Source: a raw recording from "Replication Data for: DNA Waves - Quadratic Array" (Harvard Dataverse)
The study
Cell-free polymer physics, with no cells or enzymes. Solutions of purified, stained DNA are pushed by pressure through a microfluidic channel holding a square array of fixed micropillars. DNA length, concentration, buffer and pressure vary between recordings.

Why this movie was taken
It is one of a pressure series (500 to 3000 mbar) with phage lambda DNA (48.5 kbp), 50 ng/uL in 0.1x TE; here the nominal pressure is 2000 mbar. When pressure was switched on or off is unknown. Widefield fluorescence, 10x, single grey panel. Grey is DNA-bound dye (YOYO-1 per the paper); brightness roughly follows local DNA amount and illumination. Pillars (the dark lattice, about 18 um pitch) and walls are dark. Field: mid-array (inferred), about 1.60 um/pixel (inferred). 225 consecutive raw frames, 21 ms apart, 19 ms exposure, 20.31 to 25.03 s of a 45 s recording. Contrast is fixed within this movie (gamma 0.8) and not comparable with others. Single molecules are not resolved, flow direction along the channel is not recorded, and fluid can pass several pillars between frames. Not chosen for its content; it may be uneventful.

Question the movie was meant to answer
How is DNA fluorescence distributed across the array under this pressure, and does the distribution change with time?

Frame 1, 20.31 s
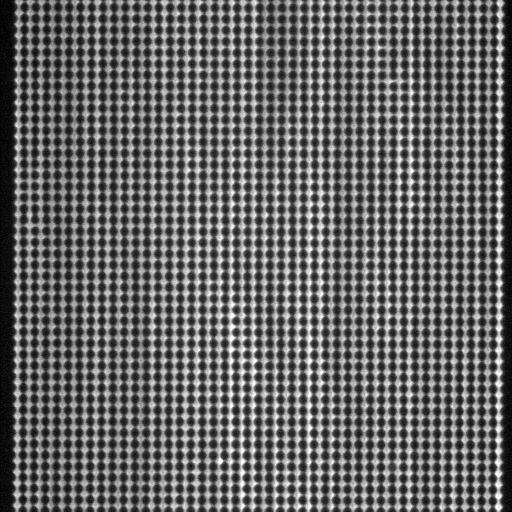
The system is a crowded solution of flexible polymers driven through a fixed obstacle course. Each lambda DNA molecule is a random coil at rest, roughly a micrometre or two across, with a contour length of about 16 µm before dye binding, close to the pillar pitch. At 50 ng/µL the coils should be near or above the concentration at which they overlap, and the low salt of 0.1x TE weakly screens their charge, swelling and stiffening them. Flow between pillars stretches the coils and entropy pulls them back. If flow deforms them faster than they relax, they store elastic stress, which in other polymer solutions can destabilise even inertialess flow. The recording asks whether such coupling redistributes DNA at 2000 mbar.

DNA already fills the array from wall to wall but unevenly. Fluorescence runs in continuous lanes between pillar columns, parallel to the side walls, as expected if flow follows the channel axis; the narrower gaps within each column look dimmer, partly because pillar blur darkens them. Several lanes near mid-channel, one nearer one wall and the lane along that wall are brighter over many pillars, while a mid-channel patch at one end is dimmer. This probably reflects uneven DNA concentration, though uneven illumination may contribute to the broad differences. One frame cannot show whether the pattern is steady or moving.

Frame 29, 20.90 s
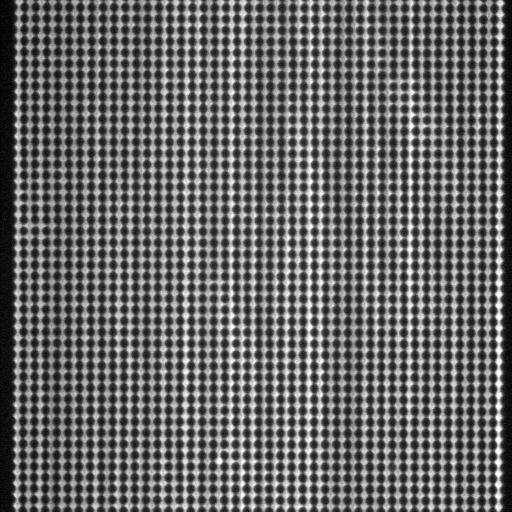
The DNA distribution is unsteady because DNA-rich and DNA-poor fluid streams along the lanes and is replaced within about 0.1 s. The streaks move away from the end of the field that holds a small fixed bright spot: a rich streak lies in the spot's half at 20.65-20.67 s, farther along at 20.69 s and at the far end by 20.71 s, just after a DNA-poor parcel entered a neighbouring mid-channel path the same way at 20.58-20.63 s. A mid-channel lane then brightens, fades and brightens again by 20.90 s. The early dim patch has filled in, so illumination cannot explain these changes.

This is about fifteen pillars per frame, or roughly 13 mm/s, so one exposure smears DNA along some fourteen pillars; streak length therefore says little about mixing between lanes.

A second pattern behaves differently. At 20.37-20.52 s an oblique DNA-rich band crosses several lanes near the path beside the spot and creeps about three lanes toward the bright wall, while the fluid in the field is exchanged more than twice. A passively carried parcel could not stay, so flow is probably gathering DNA there, perhaps through elastic stress.

The wall lane stays bright, and the spot beside its mid-channel pillar stays put, possibly DNA caught there.

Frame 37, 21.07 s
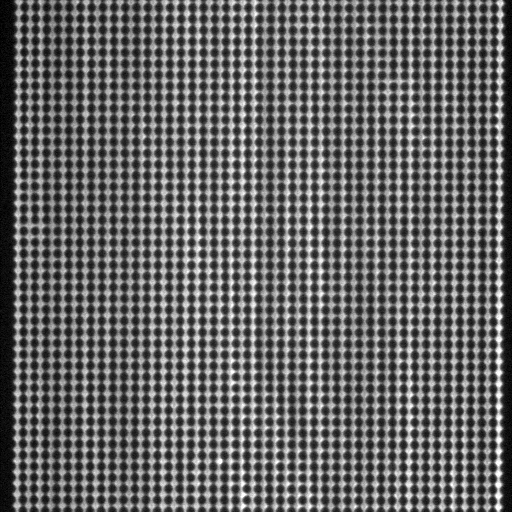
DNA-rich and DNA-poor streaks keep passing through the array, with no net build-up or clearing. The strong streak between mid-channel and the bright-wall lane at 20.90 s loses most of its contrast within about 60 ms. A mid-channel lane that was bright over many pillars persists longer, varying in strength before it is weaker by 21.07 s, while a lane a few columns away is brighter. The rapid loss fits DNA-rich fluid being swept onward. Diffusion could not do it, since lambda coils would take minutes to diffuse even one pillar pitch.

Bright streaks recur in mid-channel, so those lanes may be fed more DNA from upstream, though stronger illumination there could exaggerate this. Near the bright wall at the far end, a second oblique DNA-rich band crosses several lanes from about 20.92 to 21.05 s and edges toward that wall instead of leaving with the streaks. A place that stays enriched while its fluid is renewed suggests that DNA is held or steered there, probably in the slow fluid between successive pillars.

The small spot beside its pillar has stayed through this turnover, strengthening the case for trapped DNA, although a pillar defect remains possible.

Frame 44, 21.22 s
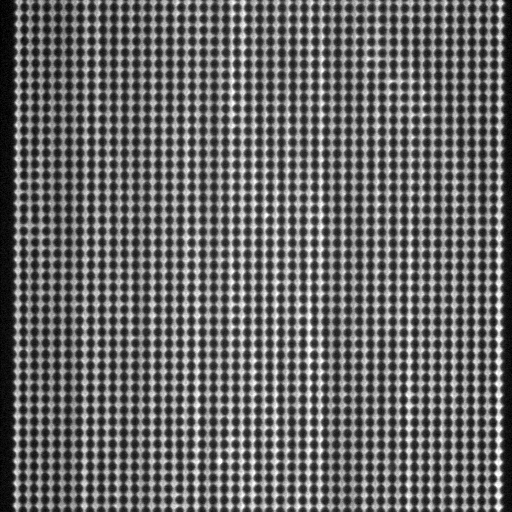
DNA-rich fluid is carried along the lanes rather than brightening in place. One strong mid-channel streak, about two lanes wide, lies mainly in the half containing the fixed spot at 21.17 s and has moved over the middle and opposite half by 21.20 s; only its far end is left by 21.22 s, when a new streak follows in lanes a little closer to the bright wall. Flow again points away from the spot's end. Aliasing is unlikely, because companion recordings at 500-1500 mbar show the same direction, with speed rising in step with pressure from about 3 to 10 mm/s.

Here the shift is about fifteen pillars per frame, roughly 13 mm/s, so fluid meets a new pillar about every 1.4 ms. Lambda DNA relaxes in roughly 0.1 s when dilute in watery buffer, and 1.4 s was measured at eightfold higher concentration (PMC10603618). Coils would therefore pass many pillars before recoiling and should be strongly stretched. Elastic stress could shape the streaks, but passive transport of upstream unevenness is enough for parcels that simply move with the flow.

The lane several columns away is bright again, favouring recurring paths. The wall lane and spot persist, without net accumulation.

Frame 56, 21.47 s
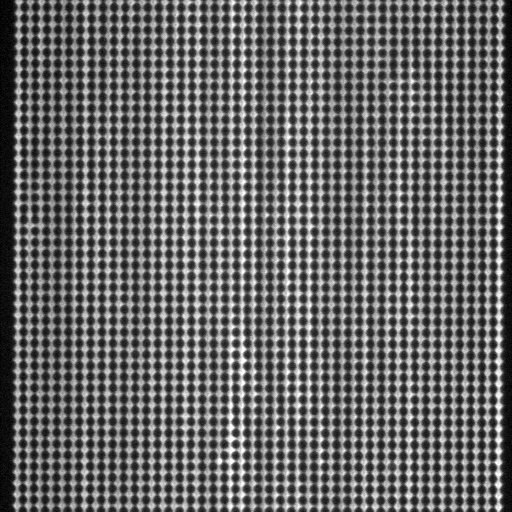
DNA-rich fluid again replaces itself along mid-channel rather than accumulating. The streak there at 21.22 s loses contrast by about 21.34 s, and lanes nearer the fixed spot are bright at 21.38 s. A strong streak then fills the spot's half of a mid-channel lane at 21.43 s, most of its length at 21.45 s and the middle and far half by 21.47 s, which is the same transport away from the spot. As it leaves, new DNA fills two lanes beside the spot, strongest at the spot's end of the field, so neighbouring paths receive their parcels at different moments.

The strong streaks are not confined to single lanes. Both the 21.22 s and 21.47 s ones shift about one lane over their length, and the latter also brightens gaps inside the pillar column. Some DNA-rich fluid probably slips sideways into the slower spaces between successive pillars. Elastic stress from stretched coils could drive that, but passive transport of an oblique streak would look similar.

A few bright gaps within columns persist near one end, possibly from adhered DNA or pillar defects.

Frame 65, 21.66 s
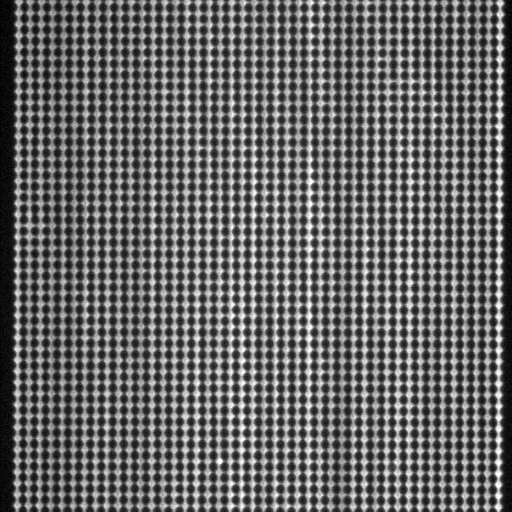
DNA-rich fluid is being swept away from the fixed spot's end. The strong two-lane streak, brightest near the spot at 21.47 s, lies mainly across the middle and far half by 21.49 s in the same lanes, and only a weaker remnant is left by 21.53 s. That fits the streak speed of roughly 13 mm/s, about fifteen pillars per 21 ms step.

DNA then brightens a lane about six or seven columns away, first in the spot's half at 21.57 s and then farther along, where it is still prominent at 21.66 s. Nothing crosses visibly between the two lanes, so they probably carry separate DNA-rich parcels. A broader parcel follows toward the bright wall: at least eight lanes there are enriched in the spot's half at 21.64 s and in the far half at 21.66 s. Supply can thus rise across many lanes at once, which fits uneven inflow from upstream better than steering between neighbouring lanes.

At this speed, with water-like viscosity, the pillar-scale Reynolds number would be about 0.1, making inertial turbulence unlikely. For the narrow streaks, elastic stress from stretched coils and uneven supply both remain possible. The spot and wall lane persist without net build-up.

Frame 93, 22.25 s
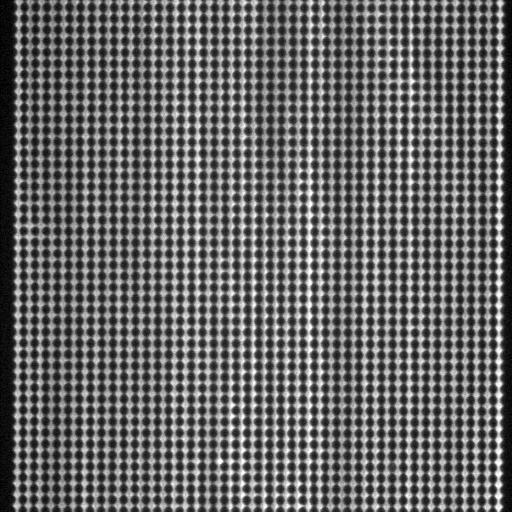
DNA-rich fluid keeps renewing itself along a few recurring paths, without settling into a steady pattern. At roughly 13 mm/s, fluid crosses the field in about 0.06 s, so this interval spans about nine refills. Even so, one mid-channel lane is bright at 21.66 s, weaker by 21.85 s, strong again at 22.06 s and, after weakening, strong at 22.25 s. Such recurrence probably reflects repeated supply from upstream or favoured flow paths, since one passing parcel could not last this long.

The brightening near the spot's path at 21.76-21.89 s is not just another streak. DNA there forms an oblique band across several lanes that creeps toward the bright wall at a small fraction of the streak speed while its fluid is replaced about twice. This is more like a slow wave, or a moving zone where DNA is gathered, than a parcel carried past.

DNA is also depleted in places. A narrow DNA-poor parcel passes along mid-channel from about 22.18 s and by 22.25 s lies between bright lanes at the end away from the spot, while a rich streak fills a lane nearer the bright wall. Uneven inflow would explain that parcel. The spot and wall lane persist, without net build-up.

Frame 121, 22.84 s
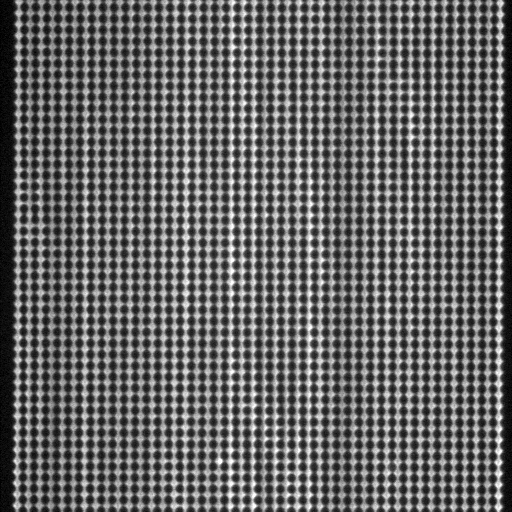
DNA-rich streaks keep being renewed, but each recurring path wanders over two or three neighbouring lanes instead of holding one lane. Toward the bright wall, the strong streak at 22.25 s is gone by 22.35 s, others appear in nearby lanes, and only a weaker one remains at 22.84 s. At 22.68 s two lanes about seven columns apart brighten together in the spot's half, and both streaks lie farther along by 22.71-22.73 s. Their shared timing suggests that parcels can arrive from upstream across several lanes at once.

Near the far corner on the bright-wall side, an oblique DNA-rich band lasts from about 22.54 to 22.65 s through roughly two refills, so there DNA is probably held or steered rather than merely carried.

The mid-channel DNA-poor patch has refilled by 22.35 s, so that depletion was brief. In contrast, a strip a few lanes wide between mid-channel and the bright-wall paths stays DNA-poor through about nine refills. Fixed illumination is unlikely to cause it, since the same lanes are not poor in a companion recording at 1500 mbar, probably of the same field. The strip probably receives less DNA from upstream, or is avoided by the flow of stretched coils. There is still no net build-up.

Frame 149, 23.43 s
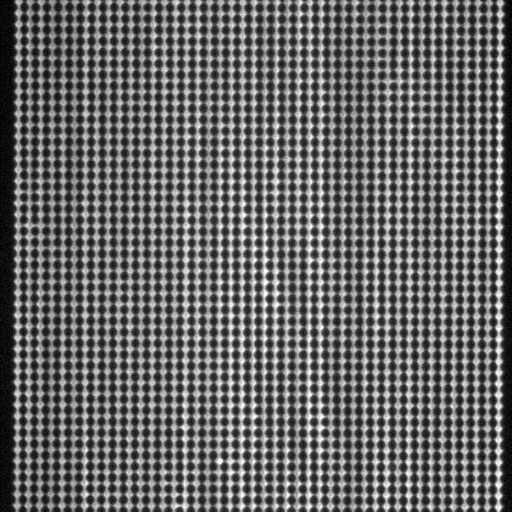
DNA keeps streaming along shifting lanes, while a slower oblique band develops across them. Between the spot's path and mid-channel, DNA-rich and DNA-poor bands lie side by side from about 23.07 s, tilted so that they reach closer to the bright wall toward the spot's end. The rich one is clear at 23.22-23.37 s and creeps about two lanes toward the bright wall, while the fluid is replaced more than twice. Passive transport would have removed it, so a slow elastic wave or shifting zone of retained DNA is more likely.

The DNA-poor strip between mid-channel and the bright-wall paths has now lasted through roughly nine more refills. Its mid-channel edge is repeatedly lined by DNA-rich fluid: a streak there is bright at 22.84 and 23.03 s, lies about one lane nearer the strip at 23.13-23.24 s, weakens by 23.32 s and is strong again at 23.43 s. That suggests long-lived uneven supply or steering with fast fluctuations on top.

Beyond the strip, at the far end, gaps inside several pillar columns are bright over a patch that swells by 23.03 s and is still larger at 23.43 than at 22.84 s. DNA probably lingers between pillars there. The spot and wall lane persist without net build-up.

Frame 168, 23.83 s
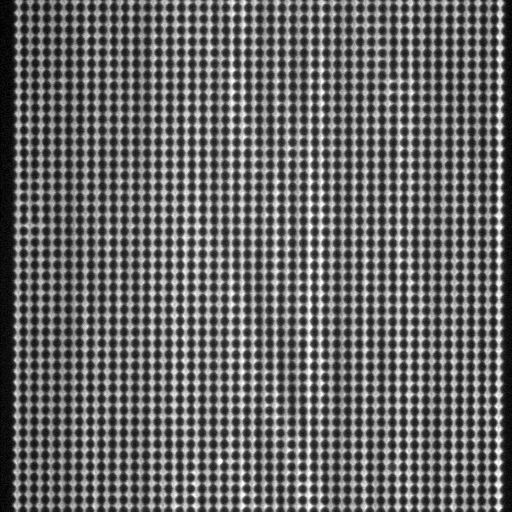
A broad DNA-rich parcel sweeps through the array, the widest enrichment so far. About fourteen neighbouring lanes from the spot's path to the bright-wall path are enriched in the spot's half at 23.49 s, the enrichment covers the middle and far half at 23.51 s, lies mainly at the far end by 23.53 s and is gone by 23.55 s. So many lanes rising together and leaving at the streak speed points to a pulse of richer fluid from upstream, not DNA gathered from neighbouring lanes.

A slow oblique pattern follows. From about 23.74 s DNA-rich and DNA-poor bands cross several lanes near the spot's path, lying closer to the bright wall toward the spot's end, with bright gaps inside the pillar columns. The streak at 23.77 s that seems to jump about four lanes is probably part of it. The poor band is still present at 23.83 s and has crept one to two lanes toward the bright wall, while fresh fluid fills another lane along nearly its whole length. Elastic stress that holds or steers DNA could sustain this.

The DNA-poor strip is briefly overrun by the broad parcel and is again less distinct by 23.83 s. The far patch of bright gaps has shrunk to its more persistent gaps. The spot and wall lane persist without net build-up.

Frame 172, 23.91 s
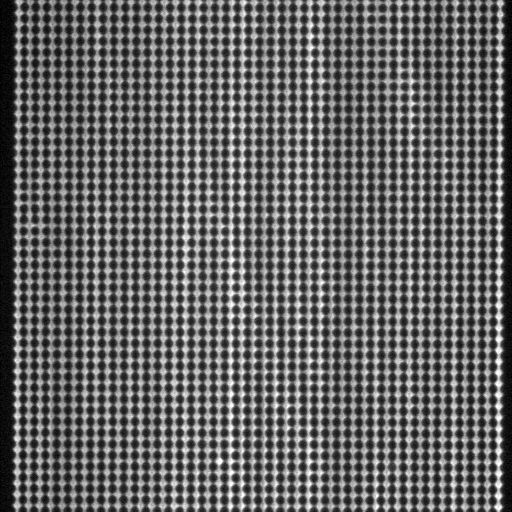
Supply to the whole bright-wall side drops as a wide DNA-poor parcel passes, while mid-channel receives successive rich parcels. From the strip beside mid-channel almost to the bright wall, about a dozen lanes are depleted in the spot's half at 23.87-23.89 s and in the far half by 23.91 s, with some lanes about 10% poorer than usual. This front is far wider than a streak and moves with the flow, so it was probably set by inflow upstream. The older DNA-poor strip looks clear again partly because this parcel covers it.

In mid-channel, the streak that filled one pair of lanes at 23.83 s fades first near the spot by 23.85 s. DNA then brightens the spot's end at 23.87 s, the middle by 23.89 s and mainly the far end by 23.91 s, matching roughly 13 mm/s. Renewal within about 40 ms suggests pulsed supply, not in step with the bright-wall side.

Near the spot's path, DNA brightest in the middle and spot's half from 23.87 s forms an oblique rich band with a poor band beside it. Both remain in nearly the same place through 23.91 s, unlike the streaks, so steering or retention by stretched coils probably contributes. The spot and wall lane persist without net build-up.

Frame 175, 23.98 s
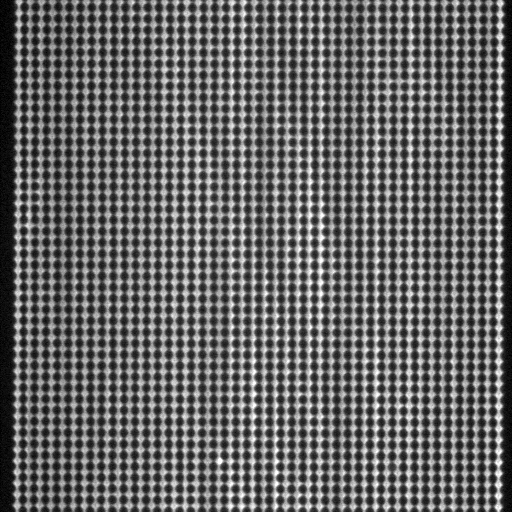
DNA supply recovers on the bright-wall side while an oblique band keeps creeping across the path near the fixed spot. The wide depleted parcel of 23.91 s remains mainly in the far half at 23.93 s and is largely swept out by 23.96 s. An oblique DNA-rich band then stands at the far corner on that side at 23.96-23.98 s, along the patch of bright gaps, so DNA collects there again soon after richer fluid returns.

Near the spot, the lane pair strong at 23.91 s still carries DNA at 23.93 s and has lost most of its contrast by 23.98 s. By then DNA fills a lane one or two columns closer to the bright wall, mainly in the spot's half. This is probably a shift of the pattern, not only a new parcel in another lane: an oblique DNA-poor band beside it moves about one lane the same way over this interval, although the fluid has been renewed.

Along the mid-channel path, the far-end streak of 23.91 s is swept out, and new DNA-rich fluid occupies the middle by 23.98 s. A narrower depleted band lies between the two paths. The spot and wall lane persist without net build-up.

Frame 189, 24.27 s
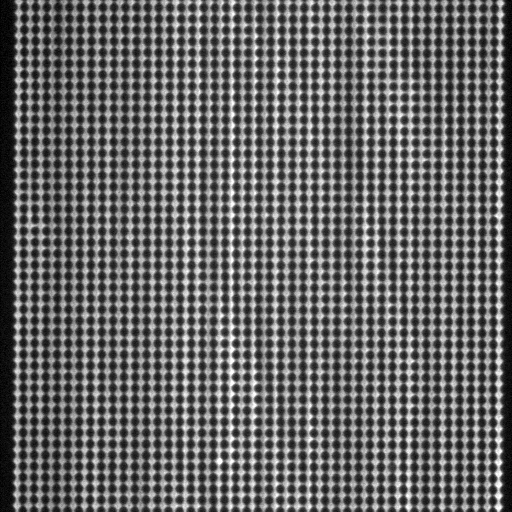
DNA-rich fluid keeps being renewed over about four to five field refills, in different lanes each time. One lane between the spot's path and mid-channel receives a distinct parcel: it is enriched in the spot's half at 24.12 s, across the middle at 24.15 s, in the middle and far half at 24.17 s and only at the far end by 24.19 s. The mid-channel lanes beyond it, rich at 23.98 s, stay near or below their usual DNA level from about 24.17 to 24.27 s. Another parcel passes along the bright-wall edge of the DNA-poor strip, from the spot's half at 24.21 s to the far end by 24.27 s.

Nearer the spot, one lane becomes rich along most of its length by 24.25-24.27 s while the lane beside it is depleted by about 10%. There the gaps inside adjoining pillar columns also brighten in the spot's half, so DNA probably slips or is steered between neighbours, although adjacent rich and poor parcels could arrive that way.

The far patch of bright gaps has regrown in its old location, suggesting a lasting local bias, perhaps in pillar geometry or adhered DNA, modulated by passing DNA. The spot and wall lane persist, without net build-up.

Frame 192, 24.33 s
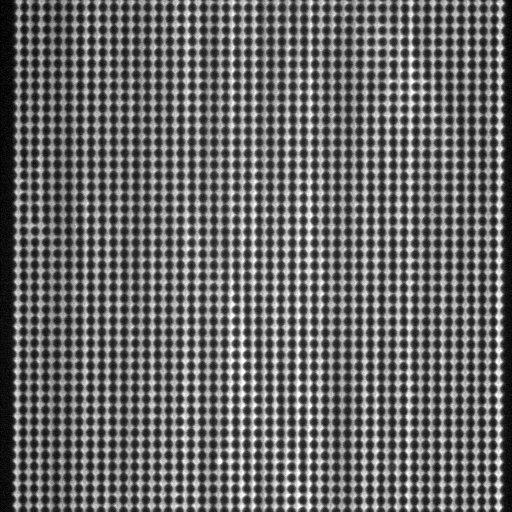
DNA-rich supply rises across several paths at once. On the bright-wall side, DNA brightens one lane mostly in the spot's half at 24.29 s, along most of its length at 24.31 s and most strongly at the far end by 24.33 s. As this parcel arrives, nearby gaps in the far patch brighten too, over more of them than at any earlier moment, so passing DNA probably feeds that patch by sideways slip or brief retention between pillars.

A second, broader parcel enters the spot's half by 24.33 s, enriching about eight neighbouring lanes from the spot's path to mid-channel. It is only arriving as the bright-wall parcel leaves, so the two sides are not supplied in step. A rise over so many lanes fits richer inflow better than DNA drawn from the lanes between.

Near the spot, the contrast between the rich lane of 24.27 s and its depleted neighbour fades as the broad parcel comes in. The DNA-poor strip persists in the far half, with richer fluid on both sides; that fits elastic steering, but also uneven supply. The spot and wall lane persist, without net build-up.

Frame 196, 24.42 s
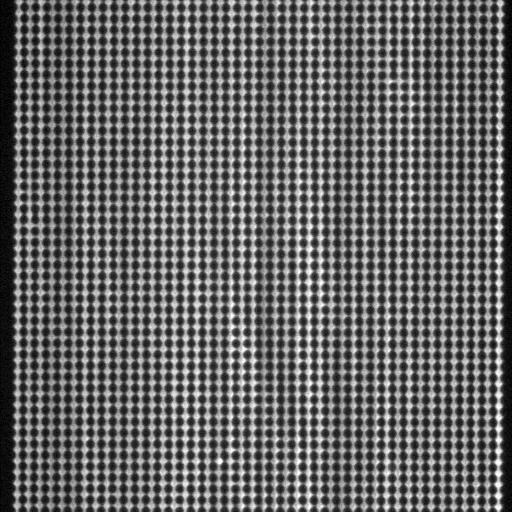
A slow DNA-poor band opens between the path near the fixed spot and mid-channel while richer parcels stream past it. The band lies mainly in the spot's half at 24.38 s and reaches into the far half by 24.40-24.42 s, so it seems to extend with the flow. But its part in the spot's half does not clear behind it: two lanes there stay about 10% poorer than usual throughout, and the band is oblique and creeps toward the bright wall. DNA is therefore probably being kept out of it, perhaps by elastic stress, although a long poor parcel could contribute.

Around it, the broad parcel of 24.33 s moves on through mid-channel, strongest in the far half by 24.38 s. On the side opposite the bright wall many lanes also become richer in the spot's half at 24.36 s and farther along at 24.38 s, so this pulse of supply reaches nearly across the channel.

The bright-wall path weakens after 24.33 s and the far patch shrinks with it, which supports passing DNA feeding that patch. Near the spot's path, a few gaps within columns brighten by 24.42 s, suggesting limited sideways slip. The older DNA-poor strip, spot and wall lane persist, without net build-up.

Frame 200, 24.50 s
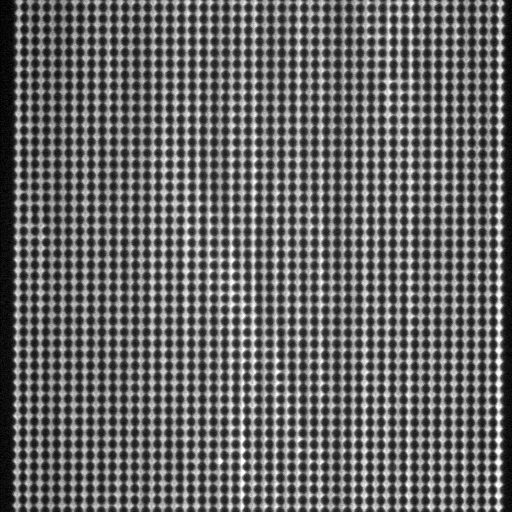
Fast renewal of the lanes and a slowly creeping oblique pattern are now clearly separate. Along mid-channel, the streak of 24.42 s weakens first near the spot by 24.46 s and has lost most of its contrast by 24.50 s, as expected when DNA-rich fluid is swept away from the spot's end.

Beside it, the narrow depleted band does not simply leave. It creeps about two lanes toward the bright wall, and an oblique DNA-rich band takes its place from about 24.46 s. By 24.50 s this rich band crosses five or more lanes, reaching closer to the bright wall toward the spot's end, with bright gaps inside the pillar columns along it. Parcels carried at 13 mm/s could not keep such a shape in place, so the band probably marks where DNA is held between successive pillars or steered sideways. In other square pillar arrays, at higher DNA concentration, DNA builds up and is shed in vortices in those gaps as waves pass (PMC10893274); a weak, local version could act here.

The bright-wall path strengthens again at 24.48 s and the far patch regrows with it, supporting a shared supply. The older DNA-poor strip loses contrast by 24.50 s; the spot and wall lane persist, without net build-up.

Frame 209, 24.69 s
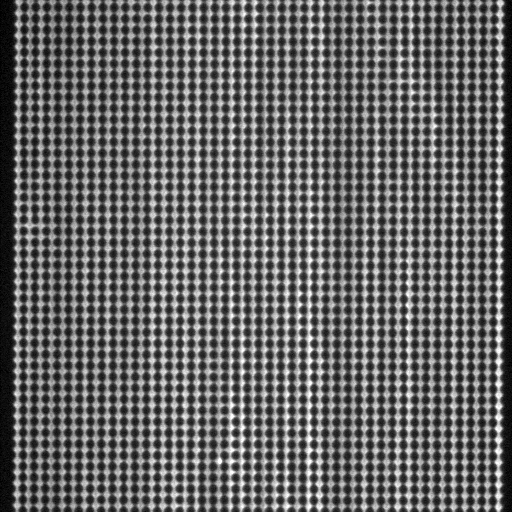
The oblique DNA-rich band outlives the fluid passing through it. It crosses several lanes between the spot's path and mid-channel at 24.50 s, is strong at 24.52 s and is still recognisable at 24.57-24.59 s, having crept about one lane toward the bright wall while the field refilled at least once. Its slow motion resembles a weak elastic wave, or a shifting zone where DNA is retained between pillars, and argues against a parcel merely carried past.

Ordinary streaks continue through it. Along the spot's path DNA fills the spot's half and middle at 24.59 s, the middle and far half at 24.61 s, and mainly the far end by 24.63-24.65 s, which is transport at the usual speed. By 24.69 s a mid-channel lane is being enriched again, first in the spot's half.

The DNA-poor strip is clear again beside mid-channel, so its weaker contrast at 24.50 s was brief. A depleted band near the wall opposite the bright one comes and goes around 24.59-24.65 s, and a rich streak passes several lanes away on the same side, so uneven supply is not confined to mid-channel. The spot and wall lane persist, without net build-up.

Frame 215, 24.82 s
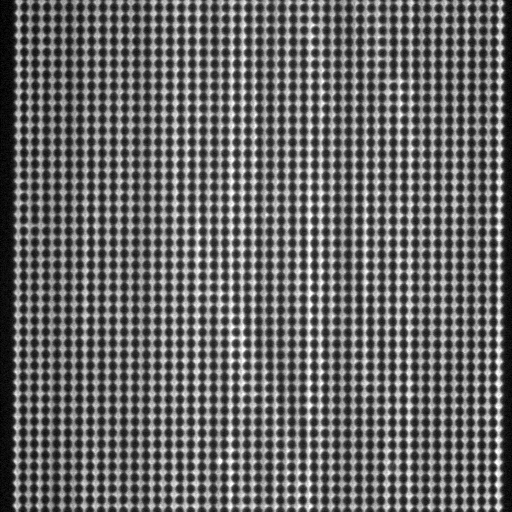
DNA-rich supply stays strong on both recurring paths, with the path near the fixed spot renewed by at least one new parcel. DNA there is brightest in the spot's half at 24.69 s, reaches the middle and far half by 24.73 s and lies mainly toward the far end by 24.76 s. New DNA fills two adjoining lanes in the spot's half by 24.80 s, and its strongest stretch is nearer the middle by 24.82 s.

The narrow depleted band between the two paths is oblique again. It persists in the spot's half from about 24.71 to 24.82 s and creeps toward the bright wall, with a rich band developing behind it, so the slow pattern returns where it stood at 24.50 s. Its recurrence at one place suggests that something local, such as pillar geometry, favours it.

The mid-channel lane keeps its route through about two refills: it weakens in the spot's half at 24.78-24.80 s, then DNA brightens it strongly again by 24.82 s. Its contents are replaced while the path persists, which fits sustained uneven inflow or a lasting elastic flow path.

The older DNA-poor strip softens, and the far patch shrinks while its most persistent gaps remain. The spot and wall lane persist, without net build-up.

